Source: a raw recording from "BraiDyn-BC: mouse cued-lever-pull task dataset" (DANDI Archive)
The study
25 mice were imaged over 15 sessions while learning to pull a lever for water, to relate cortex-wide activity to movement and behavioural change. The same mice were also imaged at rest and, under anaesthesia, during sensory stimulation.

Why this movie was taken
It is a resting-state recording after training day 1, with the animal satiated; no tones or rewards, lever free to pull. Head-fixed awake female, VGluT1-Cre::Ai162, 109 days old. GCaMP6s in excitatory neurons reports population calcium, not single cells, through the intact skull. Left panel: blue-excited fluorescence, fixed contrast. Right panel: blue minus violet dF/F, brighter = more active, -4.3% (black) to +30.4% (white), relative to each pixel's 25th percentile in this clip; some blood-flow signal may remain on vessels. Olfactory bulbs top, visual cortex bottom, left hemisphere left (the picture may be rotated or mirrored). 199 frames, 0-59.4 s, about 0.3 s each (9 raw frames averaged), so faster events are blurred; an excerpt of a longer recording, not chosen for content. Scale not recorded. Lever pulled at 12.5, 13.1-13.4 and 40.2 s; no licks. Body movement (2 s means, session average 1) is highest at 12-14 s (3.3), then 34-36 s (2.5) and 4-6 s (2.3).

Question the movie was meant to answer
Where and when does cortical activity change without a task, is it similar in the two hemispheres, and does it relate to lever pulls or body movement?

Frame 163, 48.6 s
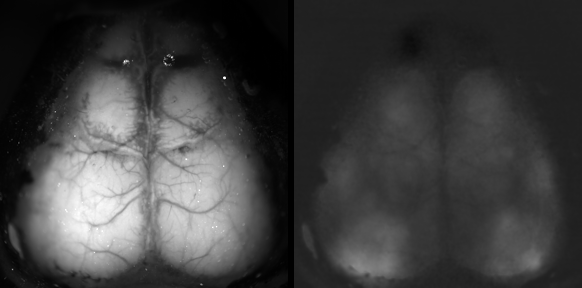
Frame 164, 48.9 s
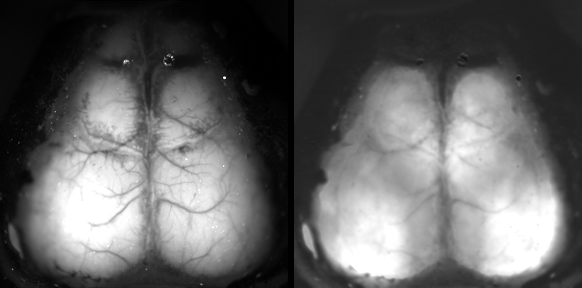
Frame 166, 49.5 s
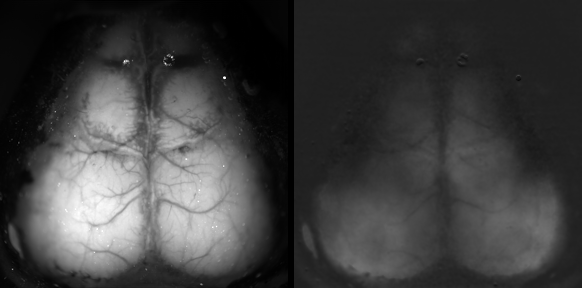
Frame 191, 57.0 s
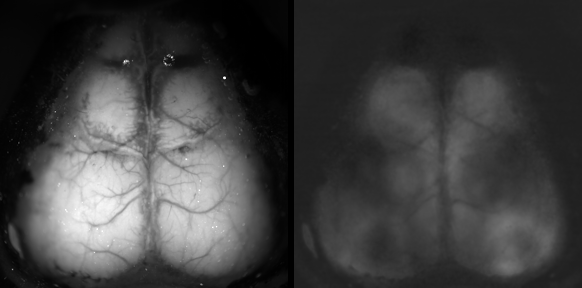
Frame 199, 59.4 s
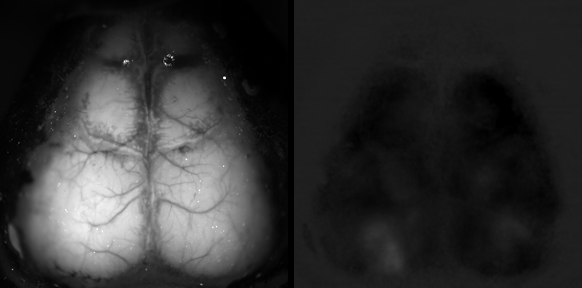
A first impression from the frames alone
Closely spaced train of large cortical events ends in a sheet-wide trough. From 48.9 s the cortex produces large events at about 48.9, 51.0, 52.8, 54.0, 55.8 and 57.3 s. Gaps are roughly 1.2-2.1 s, whereas earlier gaps were often several seconds. The leading area changes between events: visual, frontal, right visual, frontal plus right visual. At 58.5 s frontal-lateral and visual territory reaches the display floor, and at 59.4 s most cortex is still dark. This is inference: excitability may have risen and then collapsed, as in an arousal cycle, a slow oscillation with a down-state, or after-suppression of hypersynchronous events. Delayed blood-volume change after repeated bursts could deepen the trough. A sated resting mouse makes drowsiness plausible, but no state measure exists.

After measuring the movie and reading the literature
Six quick cortical bursts, then a brief dip
Near the end of this one-minute clip of a resting mouse, six brief cortex-wide bursts occurred within about eight seconds and a shallow dip in signal followed, but dips around single bursts are seen in all four resting mice checked, while the crowded train was seen only once and its cause is untested.

In the last eleven seconds of this resting recording, excitatory cortex of one mouse fired six brief, broad bursts and then the signal sank over nearly the whole dorsal sheet. That sequence is in the pixels. Six of six peaks, 7.6-20.8% dF/F, fall at the first reader's times, 1.2-2.1 s apart, and appear in the uncorrected panel too. The balance of areas shifts between bursts: visual at 51.0 s, frontal before visual at 52.8 s, frontal plus right visual at 55.8 s. The olfactory bulbs take little part. The dip reaches -3.25% at 58.5 s with 31% of cortical pixels at the display floor, deepest in frontal-lateral and visual cortex.

What the sequence means is untested. The deciding tests, whole-session intervals, the raw violet channel, pupil and field potentials, could not be run. The crowding is fragile: below p=0.05 in 3 of 8 detector settings, and in none of five other movies. The clip stops inside the dip, and a task movie of the same mouse also ends at its own minimum, deeper, without a train.

Dips around single events are better supported. In four of four resting mice, minima shortly after sharp events are lower than at shuffled times; 36 of 44 events over six movies fall below zero against 21.7 expected, though neither task movie is significant alone. Yet minima before events are about as low, so events sit between low periods and no suppression caused by them is shown. Dip depth rises with the number of recent events in this clip (rho -0.59), but the pooled relation fails without the final event, and no other resting mouse shows it significantly alone. A downward drift of the lower envelope over the minute also favours late deep troughs.

Blood flow probably contributes. The violet signal, inferred by subtraction, drops to about -1.3 to -1.5% roughly one second after events at rest. A stronger assumed correction makes the dip shallower but not absent, and it is not concentrated on vessels.

I favour ordinary cortex-wide events of quiet rest, crowded once, with low signal partly haemodynamic. Drowsiness, slow-wave bursting and interictal-like activity of the indicator line remain possible; the authors report no such aberrant activity, in a figure I could not see. The nearest paper I opened, PMC10592480, describes bilateral resting events linked to lower arousal and followed by increased haemoglobin. PMC9722264 describes bursts with silent periods. The passages read in the source paper do not discuss trains or troughs. What remains new is one train in one mouse.

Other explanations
1. Real state change or accumulated suppression (drowsiness, slow-wave-like bursting with a silent phase), 15-20%. For: the cluster; post-event dips beat shuffled times at rest in 4 of 4 mice; deeper troughs with more events in the previous 6 s (main rho -0.59, p=0.02; pooled rest rho -0.28, p=0.04). Against: p=0.09 without the final event; not significant singly in 3 of 3 other resting mice; pre-event minima equally low; 48.9 s giant has no deep trough and there is no rhythm in the autocorrelation; lower envelope drifts from -0.2 to -1.9% over the clip, which by itself makes late troughs deeper. Body movement rises to 1.9 at 54-56 s and over the clip correlates with mean activity (rho 0.39, p=0.03), so falling movement may also contribute to the trough.
2. Interictal-like activity of the GCaMP line, about 10%. For: size, spacing and rate fall in the range of PMC5604087. Against: area and amplitude vary, visual cortex takes part where that paper says events are typically absent, authors report none. Averaging 9 raw frames hides true width, so not excluded.
3. Haemodynamics or under-correction as the whole trough, about 10%.
4. Display, motion or lighting artefact for the events themselves, under 5%: events and trough are in the left panel too; image corner only -0.3 to -0.6% in the trough.

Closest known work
NEAREST: PMC10592480 (opened, passages): awake mice, wide-field calcium with haemodynamics; bilateral fluctuations at quiet rest, growing with lower arousal in anterior lateral cortex, neural events followed by total-haemoglobin increases. Same: bilateral resting events with a haemodynamic sequel. Differs: red indicator; no train or trough in the passages read. Left as new: only one crowded train with a trough, in one mouse.
PMC9722264 (opened, passages): bursts with silent periods and refractoriness, wide-field mice including Emx1-Cre with Ai162, mainly under anaesthesia; says comparable activity may occur in awake rest and reports no epileptiform activity.
PMC5604087 (opened, passages): brief events over 10% dF/F, 0.1-0.5 Hz, 0.5-1 s refractory in some GCaMP6 lines; stereotyped in a recording, typically not in visual cortex; Ai162 not in the passages returned.
PMC7758068 (opened, passages): head-fixed mice often fall asleep, with large blood-volume change; no calcium.
PMC5648115 (opened, passages): awake Thy1-GCaMP6 mouse lacks the ~1.5 Hz peak seen under ketamine/xylazine.
PMC11603655 (opened, passages): resting imaging and histamine drugs; not trains.

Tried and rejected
Could projection, averaging or excerpting have made it? Averaging 9 raw frames cannot create the events, which span several output frames, but blurs their width and order. The 25th-percentile baseline within the clip makes about a quarter of each pixel's frames negative by construction. The clip ends in the trough, so its length and end are unknown; task movie d13 also ends at its minimum, -3.87%, deeper than here and without a train. The 1:1 violet subtraction can change trough depth.
Against this reading: post-event dips do exceed shuffled times at rest, so they are not just random lows.
Against the reader's link: fragile clustering; equal pre-event minima; trough unrelated to amplitude or mean activity in the previous 8 s; trough maps differ, r=0.46 with 42 s and -0.15 with 31 s. Pooled negative counts by mouse alone: p=0.04-0.07 at rest.
Correction of my first draft: task-mouse dips were called present but weaker; they are not shown. Ten literature searches found no report of this exact sequence.

